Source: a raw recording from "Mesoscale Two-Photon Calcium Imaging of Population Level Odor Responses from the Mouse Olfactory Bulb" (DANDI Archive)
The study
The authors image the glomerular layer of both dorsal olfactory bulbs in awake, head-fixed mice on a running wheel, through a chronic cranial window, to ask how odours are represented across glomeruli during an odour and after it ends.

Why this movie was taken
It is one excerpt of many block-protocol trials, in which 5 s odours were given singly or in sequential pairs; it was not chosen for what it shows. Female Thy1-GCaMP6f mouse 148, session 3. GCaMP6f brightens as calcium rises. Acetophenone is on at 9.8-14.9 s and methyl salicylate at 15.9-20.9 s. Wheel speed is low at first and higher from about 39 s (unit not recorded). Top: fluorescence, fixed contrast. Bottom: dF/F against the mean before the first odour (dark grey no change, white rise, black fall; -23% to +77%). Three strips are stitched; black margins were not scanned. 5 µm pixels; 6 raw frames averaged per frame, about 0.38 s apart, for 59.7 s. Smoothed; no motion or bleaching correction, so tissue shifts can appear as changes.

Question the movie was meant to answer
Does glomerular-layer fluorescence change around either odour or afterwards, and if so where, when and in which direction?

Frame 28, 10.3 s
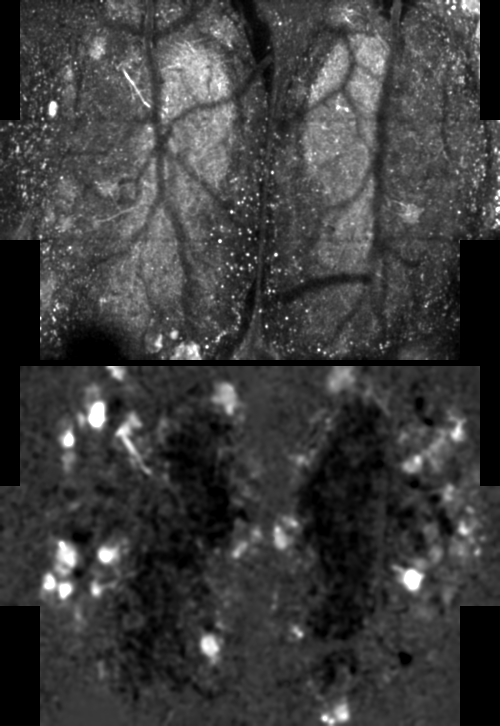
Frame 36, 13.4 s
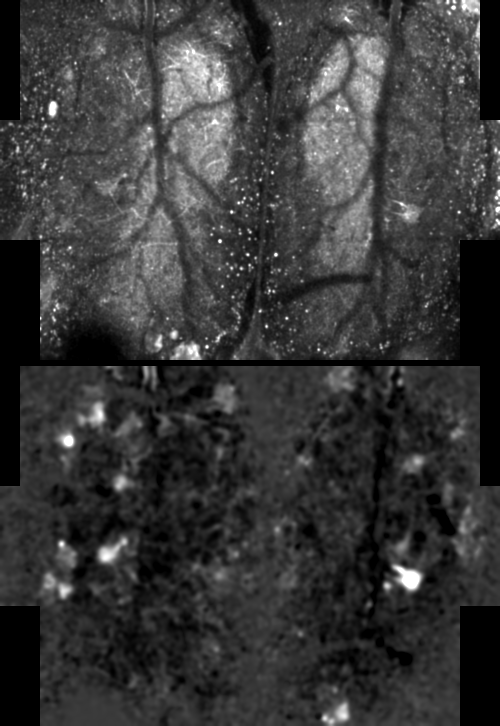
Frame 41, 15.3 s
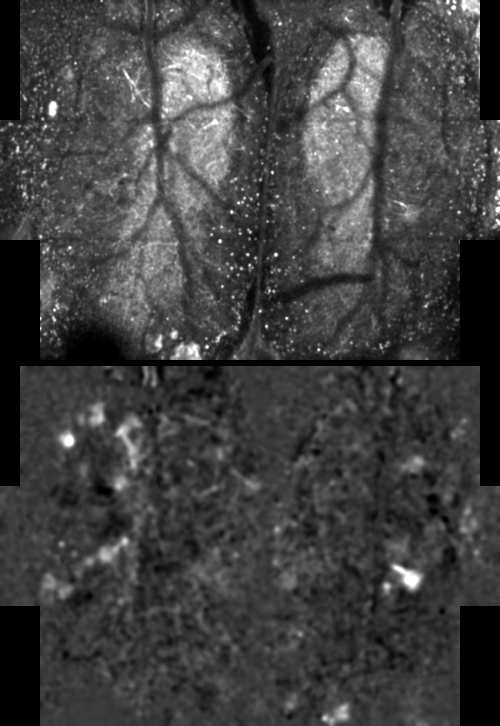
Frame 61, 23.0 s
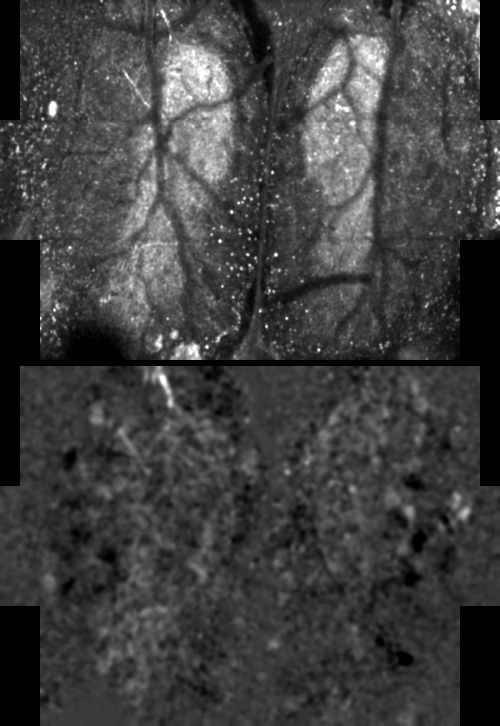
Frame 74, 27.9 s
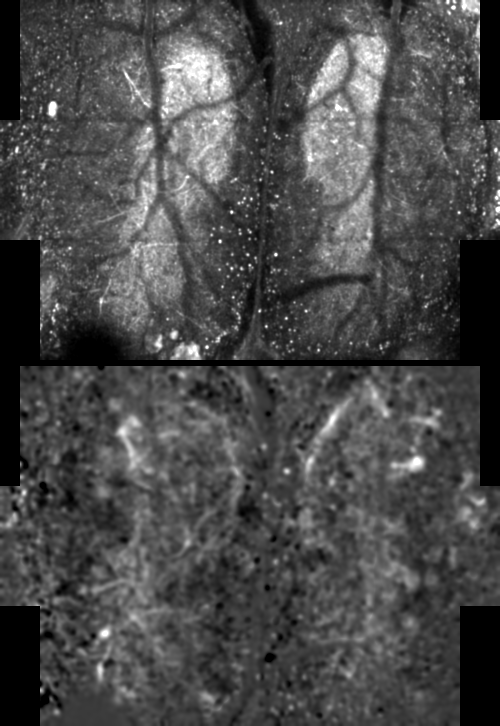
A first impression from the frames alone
One fine process is dark during acetophenone and bursts soon after each odour ends. Frames: the process is mostly 20-40% below its average during acetophenone, lifts at 15.3 s, bursts at 15.7 s, and bursts again at 21.8 s after methyl salicylate. Inference: this may be an offset-responsive or rebound-firing output neuron released from inhibition. It also bursts at 6.9 s and repeatedly later, so two offset coincidences may be chance.

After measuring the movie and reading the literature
One cell's "off" bursts track the opposite bulb
In one trial, one small neuron in a mouse's smell centre brightened just after two odours ended, but it also brightened at eight other times and usually together with patches in the opposite half, so a response to odour ending is not shown, although the two bursts were larger than those patches predict.

The test that matters could not be run: aligning this cell to odour offset over all trials, with sniffing recorded. What follows rests on one cell, one trial and two offsets.

The cell is real. A round body with two branches lies in the posterior right bulb, and its parts brighten together. Shifts are near zero before 27 s. It is dim during acetophenone, peaks at 15.7 s, and peaks again at 21.8 s after methyl salicylate. The frames were read correctly.

Release from inhibition is not supported. The cell had already dropped at 8.8 s, before the odour, and was as dim at 23-27.5 s without odour. Methyl salicylate did not suppress it, and its signal had risen by 19.9 s, before that odour ended. Eight of its ten peaks follow no offset. Two hits at this spacing has P of 0.04, or about 0.01 by step size, uncorrected for picking the process by its timing.

Its activity is shared. Of 148 distant spots, 32 follow it better than any circular shift, including 18 of 77 in the opposite bulb. Four left spots chosen on frames after 28 s predict it in untouched frames before 27 s (r = 0.71; shifts reach 0.27), and r is 0.55 before any odour. They are high at nine of ten peaks, against a 41% base rate. The rest do not follow it, so the set is selective. Sniffing or arousal is the likely cause, but this is inference.

Three results go against me. The shared signal underestimates both offset bursts: the residuals are 3.3 and 3.2 robust SD, second and third largest of 71 early frames. The left patches show no significant offset step of their own. And my first fit chose its patches from the whole trial; the clean split gives somewhat less. An added offset response in this cell therefore remains possible, at about 25%.

The cell could not be found in the other movie of this mouse. Dip-then-rise spots exceed pseudo-events in two of five other movies, and in one of them the rise is field-wide and recurs spontaneously. A left patch in this movie shows a sharper fall and offset rise than the cell does.

Frames average 0.38 s, too slow to resolve single sniffs. The source paper reports glomerular offset responses and rebound; single offset cells were shown earlier with varied odour durations; awake imaging warned that sniff bursts at odour end mimic responses. Little is left as new.

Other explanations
(1) A real offset response in this cell, with or without rebound, added to the shared fluctuation: about 25%. For: two residuals over 3 SD at 2 of 2 offsets; step P 0.008-0.015; the first burst frame (15.69 to about 16.07 s) mostly precedes the second odour, though it overlaps its valve opening by about 0.17 s. Against: 8 of 10 peaks have no offset. Release from inhibition in particular: early dip, equally dim odour-free stretch, and no suppression before the second burst (1 of 2 offsets lacks the premise).
(2) Chance alignment of private bursts: about 17%. For: single-hit probability 0.21; timing-based selection. Against: 3 of 3 early peaks coincide with the left patches.
(3) Motion, focus or bleed-through: about 3%. Against: shifts near zero before 27 s; at 15.7 s the cell gains 371 units, its surround 68.

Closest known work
Nearest for the claim: PMC3578271 (opened, passages): single juxtaglomerular cells with OFF responses, 3% of responding cells (12% inhibited), established by varying odour duration; here the duration test is missing. Nearest for my explanation: PMC3610170 (opened, passages): mitral/tufted signals in awake mice fluctuate globally with sniff bursts, sniffing quickens after odour onset and offset, and "even offset of odors could lead to apparent responses if sniff bursts occurred". Source paper PMC13066794 (opened in part): glomerular OFF responses and rebound. PMC7378796 (opened, passages): sniff locking of projection neurons in awake mice. PMC13116878 (opened, passages): basal glomerular activity depends on airflow and brain state. Not opened: PMC12044044, PMC8059884. Left as new: only that this one cell follows selected patches in the opposite bulb in one trial, which sniff-driven activity would produce.

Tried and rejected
Motion as the source of the two bursts: rejected. Neuropil bleed-through alone: rejected.
Display: traces were measured on the fluorescence panel with gamma undone, not on the dF/F panel; the excerpt is 8-bit and smoothed, and bright spots may clip.
Averaging and excerpting: six raw frames per frame (0.38 s) cannot resolve single sniffs (about 0.3 s) or order below a frame. The 60 s excerpt cannot separate offset locking from coincidence. Stitching adds nothing inside the cell, which lies within the bottom strip. No projection is involved.
First population score was polluted by bright static spots shifting at 27.5 s; it was repeated after strip-wise registration. First left-bulb fit chose patches on the full trial; replaced by a clean split.
Positive control: the same local-contrast trace recovers strong acetophenone glomeruli, and at left x90, y194 a sharper fall at 10.3 s and rise at 15.3-15.7 s.
Matching the cell in rec_16120032: not possible.

